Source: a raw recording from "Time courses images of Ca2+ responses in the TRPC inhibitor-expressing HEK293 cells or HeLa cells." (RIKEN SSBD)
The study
The authors use Fura-2 ratio imaging of cytosolic Ca2+ in cultured human cells to test 1-BP, a small-molecule TRPC3/6 inhibitor applied in the bath.

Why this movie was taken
It is one of four inhibitor-free recordings; the others show TRPC6 or TRPC7 cells, or a store-operated entry assay. Here HEK293 cells were transfected with the cation channel TRPC3 (0 uM 1-BP); which cells express it is not marked. Protocol: 100 uM ATP in Ca2+-free solution, then ATP with 2 mM Ca2+, intended to separate release from stores from entry across the plasma membrane. Switch times were not logged; estimates taken from the signal itself are ATP about 3 min and Ca2+ about 8 min, so response delays cannot be measured. Both panels show the same field. Left, grey: mean fluorescence of the two excitation channels (dye-loaded cells). Right: channel ratio (inferred 340/380 nm), log scale from blue (low Ca2+, 0.61) through cyan, green and yellow to red (high, 2.15); brightness follows dye fluorescence. 181 frames, 5 s apart, 0 to 15 min; pixel size unknown. Images were binned 2x2; the ratio was background-subtracted, lightly smoothed, is uncalibrated, comes from 8-bit exports and is not comparable between movies. Contrast is fixed.

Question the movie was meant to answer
Does cytosolic Ca2+ change during each part of the protocol, and how do individual cells differ?

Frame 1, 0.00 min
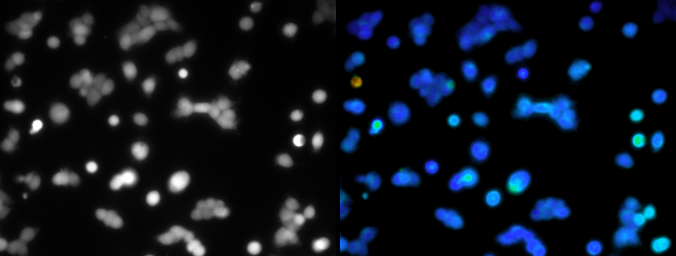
HEK293 cells keep cytosolic Ca2+ low by pumping it out across the plasma membrane and into the ER, and at the start most cells here are at that rest: single cells and clusters alike sit near the low end of the Fura-2 ratio. In HEK293 cells generally, ATP binds endogenous P2Y receptors, and Gq then activates phospholipase C, which makes IP3 and diacylglycerol. IP3 opens ER release channels, while diacylglycerol opens TRPC3, a Ca2+-permeable cation channel in the plasma membrane. ATP without external Ca2+ should therefore expose store release, and returning Ca2+ should expose entry. That entry need not all be TRPC3, because emptied stores also activate STIM–Orai channels, and the expressing cells are unmarked.

The uniform low ratio gives no sign that TRPC3 is loading most cells with Ca2+ before stimulation, although low channel activity balanced by pumping would look the same. A minority start higher: several compact, round cells have moderately raised ratios, and one small, dim cell near the edge is far above the rest, probably damaged and unable to hold its gradient. Local high patches in two very bright cells near the centre could be cell overlap, trapped dye or detector saturation, so I would not read them as Ca2+ microdomains.

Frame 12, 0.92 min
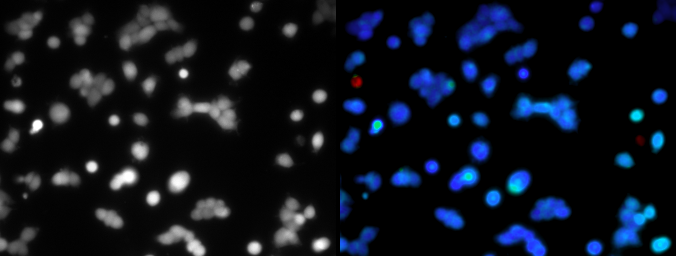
One cell near the side edge ruptures, and its neighbours answer with a brief Ca2+ rise before the estimated ATP addition. The lysing cell, one of the compact cells with a raised starting ratio, is losing its Fura-2 by 0.17 min and is a faint, high-ratio remnant by 0.33 min, as expected when a torn membrane spills cytosol. Three nearby cells begin to rise at 0.25 min, and the more distant one at the top of the cluster below follows at 0.33 min. All four peak around 0.42 min and are close to their starting levels by 0.92 min.

Spilled ATP, which cells hold at millimolar levels, is the likely signal, acting through P2Y receptors and IP3; the nearest-first order fits a diffusing messenger, and in microglia apyrase or a P2 blocker stops Ca2+ waves from one injured cell [PMC5553643]. The movie does not identify it or separate release from entry. Cells touching the cluster responder stay low, as does a compact cell no farther away, so sensitivity or local exposure differs. The fast recovery shows that Ca2+ clearance works in these cells. Elsewhere most cells remain at rest, while the dim cell suspected of damage climbs further.

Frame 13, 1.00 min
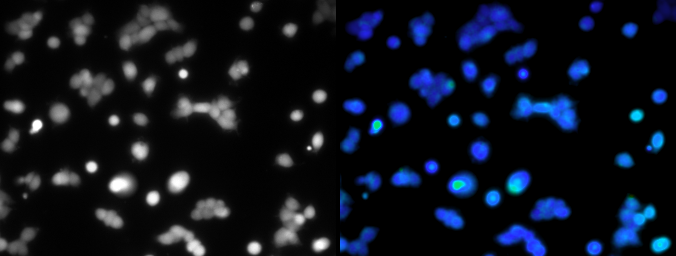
Loosely attached and dead cells are displaced all at once while the healthy cells keep their low Ca2+. Within one 5 s step, both failing cells disappear: the dim, very high-ratio cell and the faint remnant of the lysed one. A small, dye-bright, low-ratio body appears near the remnant's former site. One bright two-lobed pair also collapses into a rounder outline, as if one cell rolled over or against its partner.

Such simultaneous, scattered movement probably means moving bath fluid dislodged weakly held cells; two independent losses are less likely. No widespread Ca2+ rise accompanies it, so any mechanical stimulus or released ATP was insufficient to trigger one within this step.

The pair's high-ratio patch shifts with the rearrangement and coincides with its brightest region, strengthening the case for overlap or saturation rather than a local Ca2+ signal. Most attached cells therefore remain at rest before the main stimulus.

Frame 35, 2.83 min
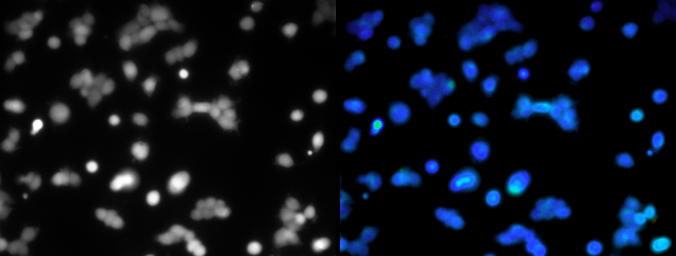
Most cells hold cytosolic Ca2+ at rest for nearly two more minutes, so neither the lysis nor the displacement at 1.00 min set off a lasting or spreading response. Clusters and most single cells keep the same low Fura-2 ratio, with no sign yet of an ATP response.

A few cells near the earlier lysis were still slightly raised at 1.00 min and settle lower, mostly by about 1.6 min. They are probably clearing Ca2+ left from that response, or from a small local disturbance when the fluid moved. Reduced Ca2+ leak after a change to Ca2+-free solution would look similar, but the switch was not logged.

The bright pair slowly resumes a two-lobed outline, perhaps as its cells settle back onto the substrate. Its high-ratio patch lengthens with the bright region and fades, so thickness, overlap or saturation still explains it better than local Ca2+ release.

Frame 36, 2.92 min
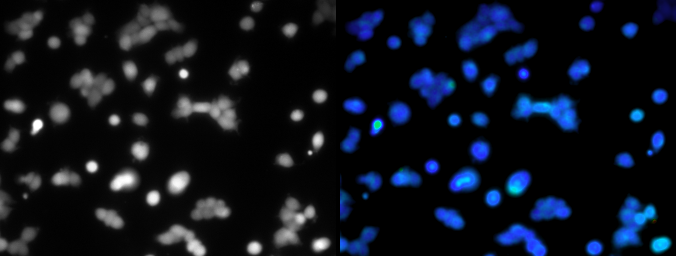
The cells stay at rest over this 5 s step: no cell or cluster shows a Ca2+ change beyond frame-to-frame flicker, so no ATP response is visible yet. Because the switch was not logged, ATP may not have reached the cells, or their receptors may not yet have driven detectable release.

This is a useful baseline just before the estimated stimulus. Leak into the cytosol and removal by pumps are in balance, and modest differences between cells persist, with some compact cells and the cell bridging two clusters slightly above most neighbours. Those offsets could reflect different resting leak, cell health or dye behaviour; with expression unmarked, they cannot be assigned to TRPC3.

The high-ratio patch at one end of the bright oval cell also holds its place. Free Ca2+ would normally spread and be cleared within seconds without a sustained source, and this patch lies on a dimmer, blurred fringe well below the brightness limit that the cell's centre reaches. Trapped dye or a second, out-of-focus cell is therefore likelier than saturation.

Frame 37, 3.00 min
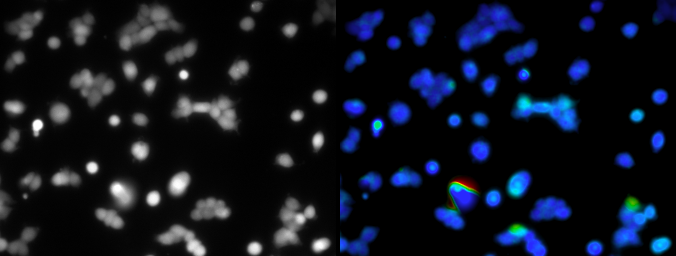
The first cells raise cytosolic Ca2+, probably because ATP has just arrived. Within this 5 s step, one cell at the top of each of two lower clusters and one cell at each end of the bridged cluster move above their resting ratios, while many of their touching neighbours stay low. Responders so far apart fit a signal delivered through the bath, and the staggered start fits cells differing in local ATP exposure, P2Y receptors or the IP3 needed for release. With Ca2+-free medium intended, ER release is the likely source, so these early responders need not be the TRPC3 expressers.

Fluid probably moved too: the bright pair is dislodged and a small bright cell reorients. Flow alone could stimulate cells, but the displacement at 1.00 min triggered no comparable responses, which favours ATP. The pair's extreme ratio edge is not Ca2+; it moved between the two excitation exposures.

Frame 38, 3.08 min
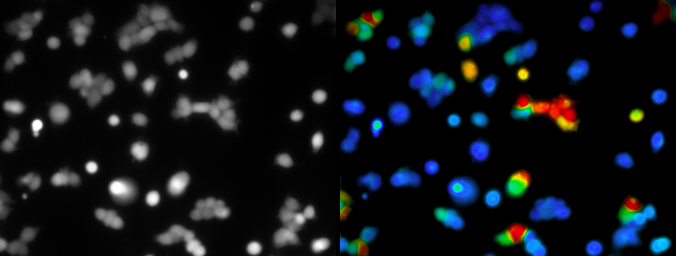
The ATP response becomes widespread but not synchronous: within 5 s, nearly the whole bridged cluster goes from slightly raised to very high Ca2+, while the large top cluster stays mostly at rest except at one edge. So steep a rise suggests that IP3 crossed a threshold in each cell and Ca2+ then promoted its own release through IP3 receptors. With Ca2+-free medium intended, stores remain the likely source.

At 3.00 min, cells at both ends of the bridged cluster were already slightly raised, so shared exposure could explain its rise without spread from one cell. Gap-junction coupling remains possible, but a cell touching a strong responder at one end lags well behind.

The bright oval cell now reads highest at the end opposite its resting patch. A release wave or two overlapping cells could do this; saturation is an unlikely cause of the lag at the patch end, which is too dim. The dislodged pair loses its extreme edge, confirming motion; its bulk stays low.

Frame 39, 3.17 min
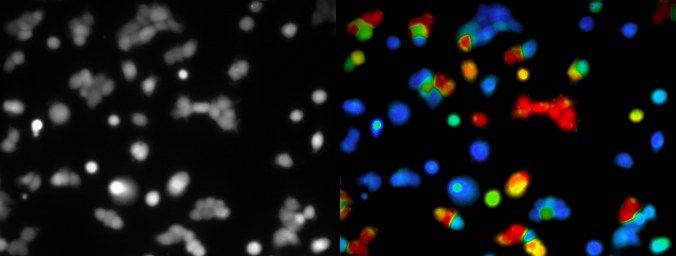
The cells continue to join the ATP response one by one, each going from a small rise to a steep one. The laggard in the bridged cluster has caught up, leaving that cluster uniformly high. An isolated cell that was only slightly raised at 3.08 min is now near the top of the scale, so contact is not required. This fits each cell's IP3 receptors reaching their own threshold for self-amplifying ER release.

Abrupt ratio steps still separate touching cells in several clusters, and the large top cluster has only begun a slight rise beyond its one strong edge cell. Strong gap-junction coupling is therefore unlikely to set the timing; ATP exposure, receptor number or store sensitivity probably does. Several single cells remain at rest.

Two compact, dye-bright cells rise only to middling ratios, perhaps early in their responses or buffered by more Fura-2. The oval cell's lower end is catching up, consistent with a slow wave or, more likely, two overlapping cells.

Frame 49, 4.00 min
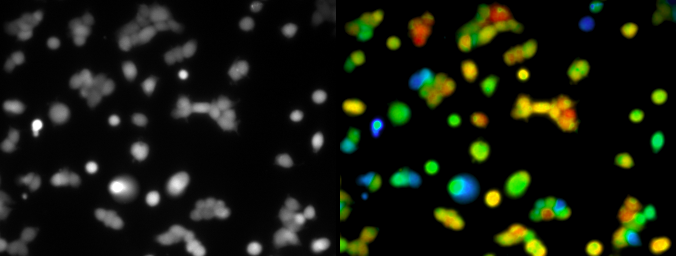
The ATP response passes from recruitment into recovery: late cells are still joining while early ones clear their Ca2+. The bridged cluster slides from its maximum but is still clearly raised at 4.00 min, as expected if ER stores run down without external Ca2+ to refill them while pumps remove what was released. In a left-hand triplet, one end cell spikes by 3.33 min, the cell beside it peaks near 3.6 min as the first falls, and the third barely responds. Most cells elsewhere decline more slowly, perhaps because IP3-driven release continues.

The large top cluster is recruited piecemeal: the part next to the early edge cell fires by 3.25 min, the opposite arm starts separately at about the same time, the cells between follow near 3.42 min, and the uppermost cell peaks last, near 4.00 min. Two separate starts argue against a single relay from the edge cell; uneven ATP exposure or sensitivity, perhaps with local relay, fits better. Elsewhere, a resting cell touching strong responders, and one isolated cell, remain low.

Several compact cells hold steady middling ratios, making "early in their responses" less likely for them; buffering or slow clearance fits better, although detector saturation could cap the brightest ones. None of this identifies TRPC3 activity.

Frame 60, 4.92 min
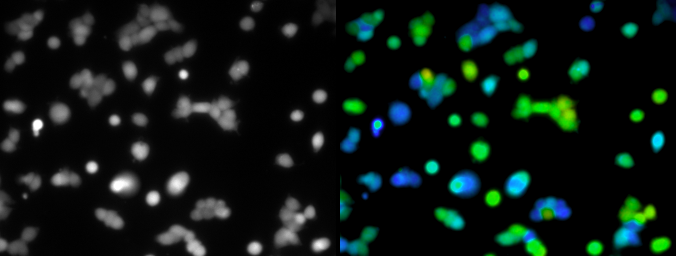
The cells are now mostly in recovery, with Ca2+ removal outpacing release: nearly every responder falls steadily while ATP is probably still present, as expected if stores are depleted or IP3 signalling desensitises. A few late cells still fire. In the left-hand cluster, one of two cells that had lagged beside strong responders is high by 4.33 min while the other stays low. In the lower cluster near the far edge, cells climb to the top of the scale at 4.33 min, then decline.

Recovery speed is not set by start time. The top cluster peaked late yet is mostly near rest, whereas the bridged cluster peaked early and remains intermediate. Pump capacity, store content or lingering IP3 probably differ. If the bath is truly Ca2+-free, TRPC3 entry cannot explain the slow cells.

Some compact cells are slowly falling too, which favours slow clearance over saturation in those. One isolated cell still has not responded.

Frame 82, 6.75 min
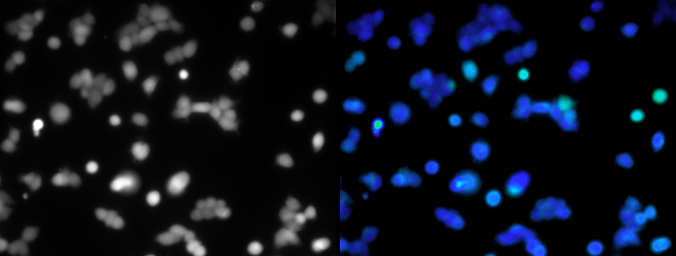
The cells finish clearing the ATP-evoked Ca2+: most clusters and single cells are near rest by 6.75 min, and none visibly fires again. A response that decays without a plateau is what store release into Ca2+-free medium should give, with pumps exporting Ca2+ or returning it to the ER. TRPC3 and store-operated channels could be open now, but without external Ca2+ their entry would not show.

Recovery remains cell-specific. The bridge and most of its cluster settle by about 6.2 min, while two touching cells at one end stay raised. In the lower cluster, a single high cell falls to its neighbours' level without raising them, further evidence against strong coupling. Several compact cells also decline, so slow clearance or buffering explains them better than saturation; two near the side edge and one above the bridge remain among the highest, alongside the last raised cell of the bridged cluster.

The oval cell's resting patch persists while the opposite end clears, again suggesting an artefact.

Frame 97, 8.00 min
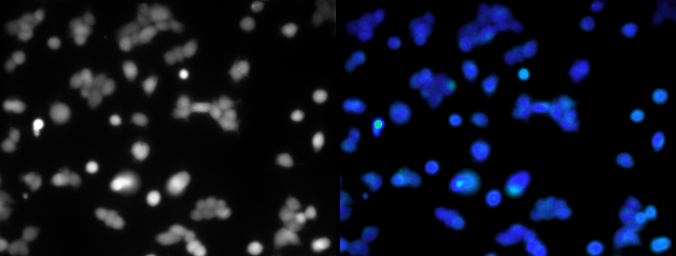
The slowest cells finish clearing their ATP-evoked Ca2+, bringing nearly the whole field close to rest. The two compact cells near the side edge fall smoothly from moderately to only slightly raised ratios, the last high cell in the bridged cluster nearly joins its neighbours, and the compact cell above the bridge, also falling, is left the most raised of the slow cells. The side-edge cells' steady decline rules out fixed dye saturation in them and shows that pumps were still winning. They probably had slower pumps, more Ca2+-buffering dye or longer IP3-driven release, which this movie cannot separate.

No cell shows a clear new rise, so there is no sign yet of Ca2+ entry. This low level does not mean the channels are closed: TRPC3 may be held open by diacylglycerol, and Orai by STIM sensing emptied stores, with little external Ca2+ to carry. It is therefore a useful baseline for Ca2+ return. Local patches in the oval cell and the dye-bright pair persist through this recovery, again favouring an artefact.

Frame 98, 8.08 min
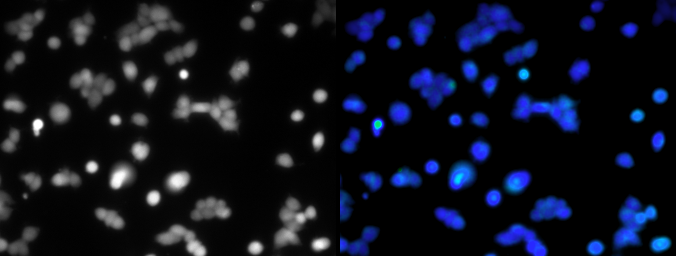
The cells keep cytosolic Ca2+ low across this step, but moving fluid has probably reached them, perhaps the Ca2+-containing solution. The dye-bright pair swings round and the bright oval cell tilts within 5 s, while firmly attached clusters stay in place, much like the disturbances at 1.00 and 3.00 min. Clusters, single cells and the bridged cluster all keep their near-resting ratios, so no Ca2+ entry is detectable yet. Any open TRPC3 or Orai channels may still lack external Ca2+, or early influx may be matched by pumps. Flow by itself again evokes no general rise, although stores partly emptied by ATP could mute such a response.

The ratio patches change with the movement: the pair's lengthens along its brightest region, and the oval cell's end patch weakens as a central one appears where dye is brightest. Thickness, overlap or saturation explains this better than local Ca2+ entry, and makes dye trapped at one end of the oval cell less likely.

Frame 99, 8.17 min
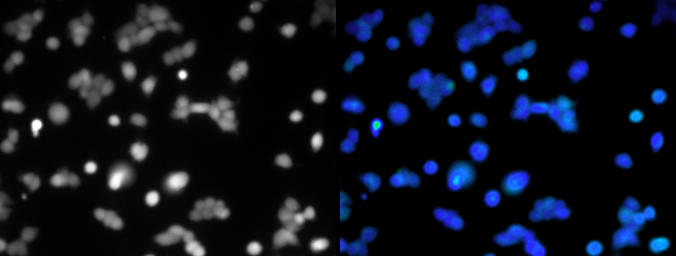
Many cells begin a slight cytosolic Ca2+ rise, probably the first sign that external Ca2+ has returned and is entering faster than pumps can remove it. About half of the cells move a little above their 8.08 min ratios, including one in the far-edge cluster, the cells at one end of the bridged cluster, the upper part of the lower central cluster, one end of the short chain beneath the large top cluster and a small isolated cell. Across whole cells, this is not the edge pattern expected from the slight shift of the field, but it is small enough to need later confirmation.

The onset is uneven: the bridge and the upper cell at the opposite end rise about as much as the first end, while the lower cell beside it, most of the large top cluster and many single cells barely change. Differences in TRPC3 expression could cause this, but so could Orai activity, pump strength or Ca2+ arrival. Fresh ATP could also release remaining stores. The dye-bright pair is still turning and its patch shrinks, so I would not count it as a responder.

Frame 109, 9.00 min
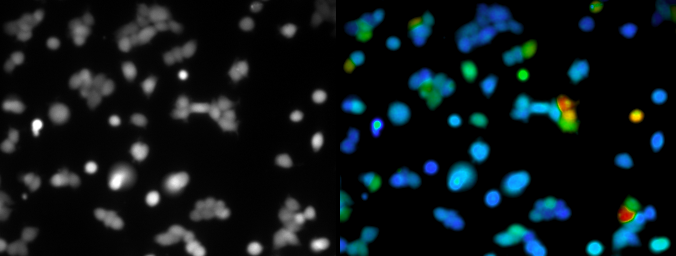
The cells now take up Ca2+ as external Ca2+ probably returns, confirming most of the slight rises at 8.17 min. Unlike the ATP spikes, most rises are gradual, climbing for nearly 50 s without a clear peak, as expected when sustained entry outpaces pumping. Many cells gain only a little, whereas a minority reach high ratios, including several at one end of the bridged cluster and one in the lower far-edge cluster.

This unevenness was not visible in the ATP response: the bridged cluster rose throughout then, but its bridge and opposite end now lag. The large top cluster also answered ATP yet barely changes. Strong cells are therefore candidate TRPC3 expressers, with Orai perhaps supplying the weaker rise, though Orai activity, pump strength and buffering could also differ.

The far-edge cell surges between 8.58 and 8.75 min, and one upper-cluster cell jumps after 8.83 min; Ca2+-promoted store release may amplify entry there. Touching neighbours remain distinct, again arguing against strong coupling.

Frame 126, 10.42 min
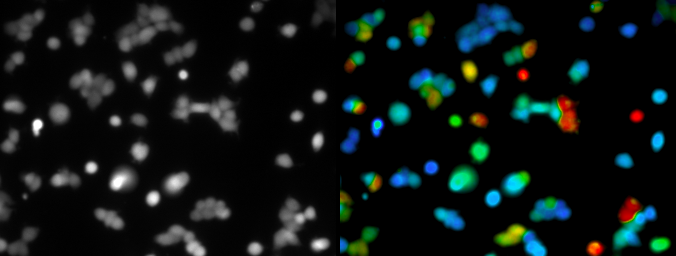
Sustained Ca2+ entry is separating the cells into stronger and weaker groups. The high end of the bridged cluster reaches the top of the scale by 9.25 min and holds there to 10.42 min, unlike the decaying ATP response. A persistent source must therefore be offsetting the pumps, though display or dye saturation could hide further rises. TRPC3 held open by diacylglycerol is a good candidate; Orai could contribute, and could account for weaker rises in the bridge and far end.

Kinetics also differ. A compact cell above the bridge climbs steadily for the whole interval, and one near the lower edge rises late, perhaps because more Fura-2 buffers slow entry. An elongated single cell jumps between 9.50 and 9.67 min, then levels off, while one cell in each of two clusters peaks near 9.67 min and partly falls, suggesting brief store release on top of entry. The large top cluster stays low.

One end of the bright oval body rises behind a fixed boundary, strengthening the case for two overlapping cells.

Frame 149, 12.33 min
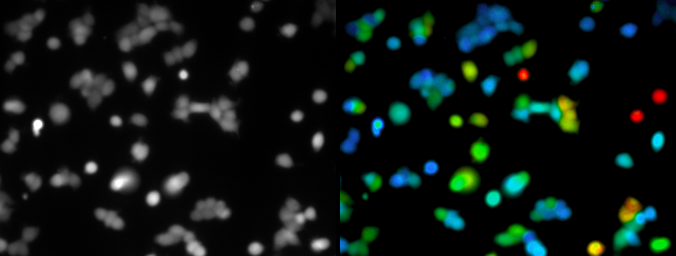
The strongest responders now slowly lower their Ca2+ while other cells keep gaining it, so pumping has overtaken entry only in some cells. The high end of the bridged cluster leaves the top of the scale by 11.08 min and reaches intermediate-high ratios by 12.33 min; the far-edge cell follows later, and the elongated single cell also falls. Simultaneous rises elsewhere argue against a general loss of external Ca2+. Instead, TRPC3 or Orai may be inactivating through Ca2+ or protein kinase C, diacylglycerol may be waning, or Ca2+–calmodulin may be boosting the plasma-membrane pump. The high plateau was therefore temporary.

One compact cell near the side edge stays low until about 10.75 min, then accelerates to maximum by 12.00 min. It keeps its dye, so it has not lysed like the early cell; delayed entry, store release or failing Ca2+ control could explain it. Several dye-bright cells creep upward, fitting slow buffering by Fura-2, while the large top cluster remains low.

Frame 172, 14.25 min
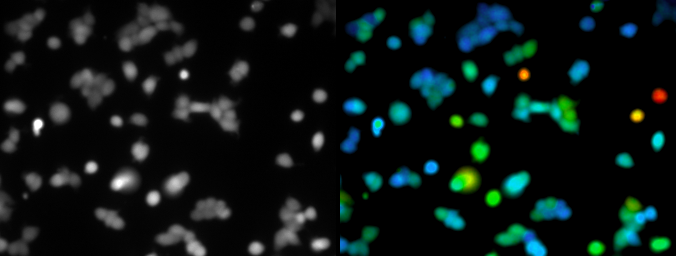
The cells are mostly relaxing toward a lower balance between Ca2+ entry and removal. The bridged cluster's strong end falls to middling ratios, quickly until about 13.3 min and then more slowly, while the far-edge cell and elongated single cell also decline. TRPC3 or Orai inactivation, fading diacylglycerol or stronger pumping could do this. Nearly all remain above their 8.00 min level, so residual entry probably continues.

Decay is still cell-specific. In a left-hand pair, the higher cell drops almost to its neighbour's steady level without raising it. One compact cell below the oval body keeps climbing, arguing against complete loss of external Ca2+. The oval body's raised end falls nearly to the level of the rest, which hardly changes, as expected if it is a separate cell relaxing. The large, blurred part of the dye-bright pair, which showed little ATP response, instead creeps higher while its small lobe levels off, so it too probably holds more than one cell.

Both compact cells near the side edge leave the maximum, the outer one only late, making irreversible failure of Ca2+ control less likely. The large top cluster stays low despite its earlier ATP response, so entry there is weak or well matched by pumps.

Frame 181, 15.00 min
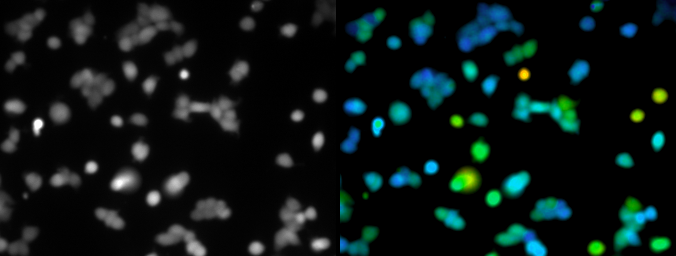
The cells end the recording with Ca2+ removal still outpacing entry in the highest responders, while most others hold nearly steady. The outer compact cell near the side edge changes most: it falls from the top of the scale to about its neighbour's level in 45 s and keeps its dye. Its pumps and membrane barrier therefore still work, so its high Ca2+ was not terminal failure. The compact cell above the bridge and the far-edge cell decline more slowly. The compact cell below the oval body, climbing earlier, has now turned downward.

The bridged cluster's strong end settles at a middling ratio, which fits residual entry nearly balanced by pumping. The large top cluster stays low.

Overall, ATP raised Ca2+ transiently in most cells, probably from stores, whereas the later phase gave uneven, longer rises consistent with entry. TRPC3 could explain the strongest, but without an expression marker or TRPC3-free control its share cannot be separated from Orai's.

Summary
HEK293 cells keep cytosolic Ca2+ low by pumping it out and into the ER. Known P2Y signalling lets ATP produce IP3, which releases ER Ca2+, and diacylglycerol, which opens TRPC3; emptied stores also activate Orai. Most cells began at rest, although a lysing cell was followed by brief rises in four nearby cells (0.25–0.92 min). From 3.00 min, cells joined a widespread, staggered response, seen at about nine in ten sites sampled. The bridged cluster rose within seconds; the large top cluster was recruited piecemeal from two places, its uppermost cell peaking near 4.00 min. Ca2+ then fell without a lasting plateau, nearly reaching rest by 8.00 min, as expected for store release without external Ca2+ to sustain it. From 8.17 min, slower and more uneven rises fitted Ca2+ entry. One end of the bridged cluster reached the top of the scale by 9.25 min and stayed there beyond 10.42 min, while the large top cluster remained low. The strongest early responders then declined as several compact cells rose later. By 15.00 min nearly all sampled cells remained above their 8.00 min level, probably because residual entry nearly balanced pumping.

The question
Yes: cytosolic Ca2+ changes in both parts, and cells differ in threshold, timing, size and recovery. The movie answers this clearly in qualitative terms. Frames at 3.00–4.92 min show the ATP response, 8.00 min the recovery, and 9.00–15.00 min the entry-like phase. Recovery differs between cells at 4.92 min, and rises differ sharply within clusters at 9.00 min. The mechanism is answered only partly. Release followed by entry fits the sequence, but unlogged switches prevent delay measurements, the uncalibrated ratio does not give concentrations, and the brightest cells reach the recording's intensity limit. Strong later responders may express TRPC3, but without an expression marker or TRPC3-free control, Orai and differences in pumping remain alternatives. The inhibitor-free TRPC7 recording has a similar two-phase shape and uneven later rise, so the pattern alone does not identify TRPC3.

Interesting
1. A lysing cell was followed by Ca2+ rises in some neighbours, the farthest responder slightly later, before the estimated ATP addition. Spilled ATP is a plausible danger signal. I am confident of the timing but only moderately of the cause, from one event. Laser lysis with apyrase or P2Y blockers would test it.

2. ATP response and later entry were largely uncoupled: across cells their sizes correlate only weakly, the large top cluster answered ATP but barely rose afterwards, and only one end of the bridged cluster rose strongly. TRPC3 expression could set this difference. The pattern is clear, the explanation tentative. Tagged TRPC3, mock-transfected controls, and separate TRPC3 and Orai blockers would test it.

3. Compact cells often had slow kinetics; one near the side edge reached maximum by 12.00 min, then partly recovered while keeping its dye. Dye buffering, slow pumps or temporarily impaired Ca2+ control could explain this. I am confident of the recovery, unsure of the cause. Varying dye load, using a low-affinity indicator and adding a viability marker would separate these.

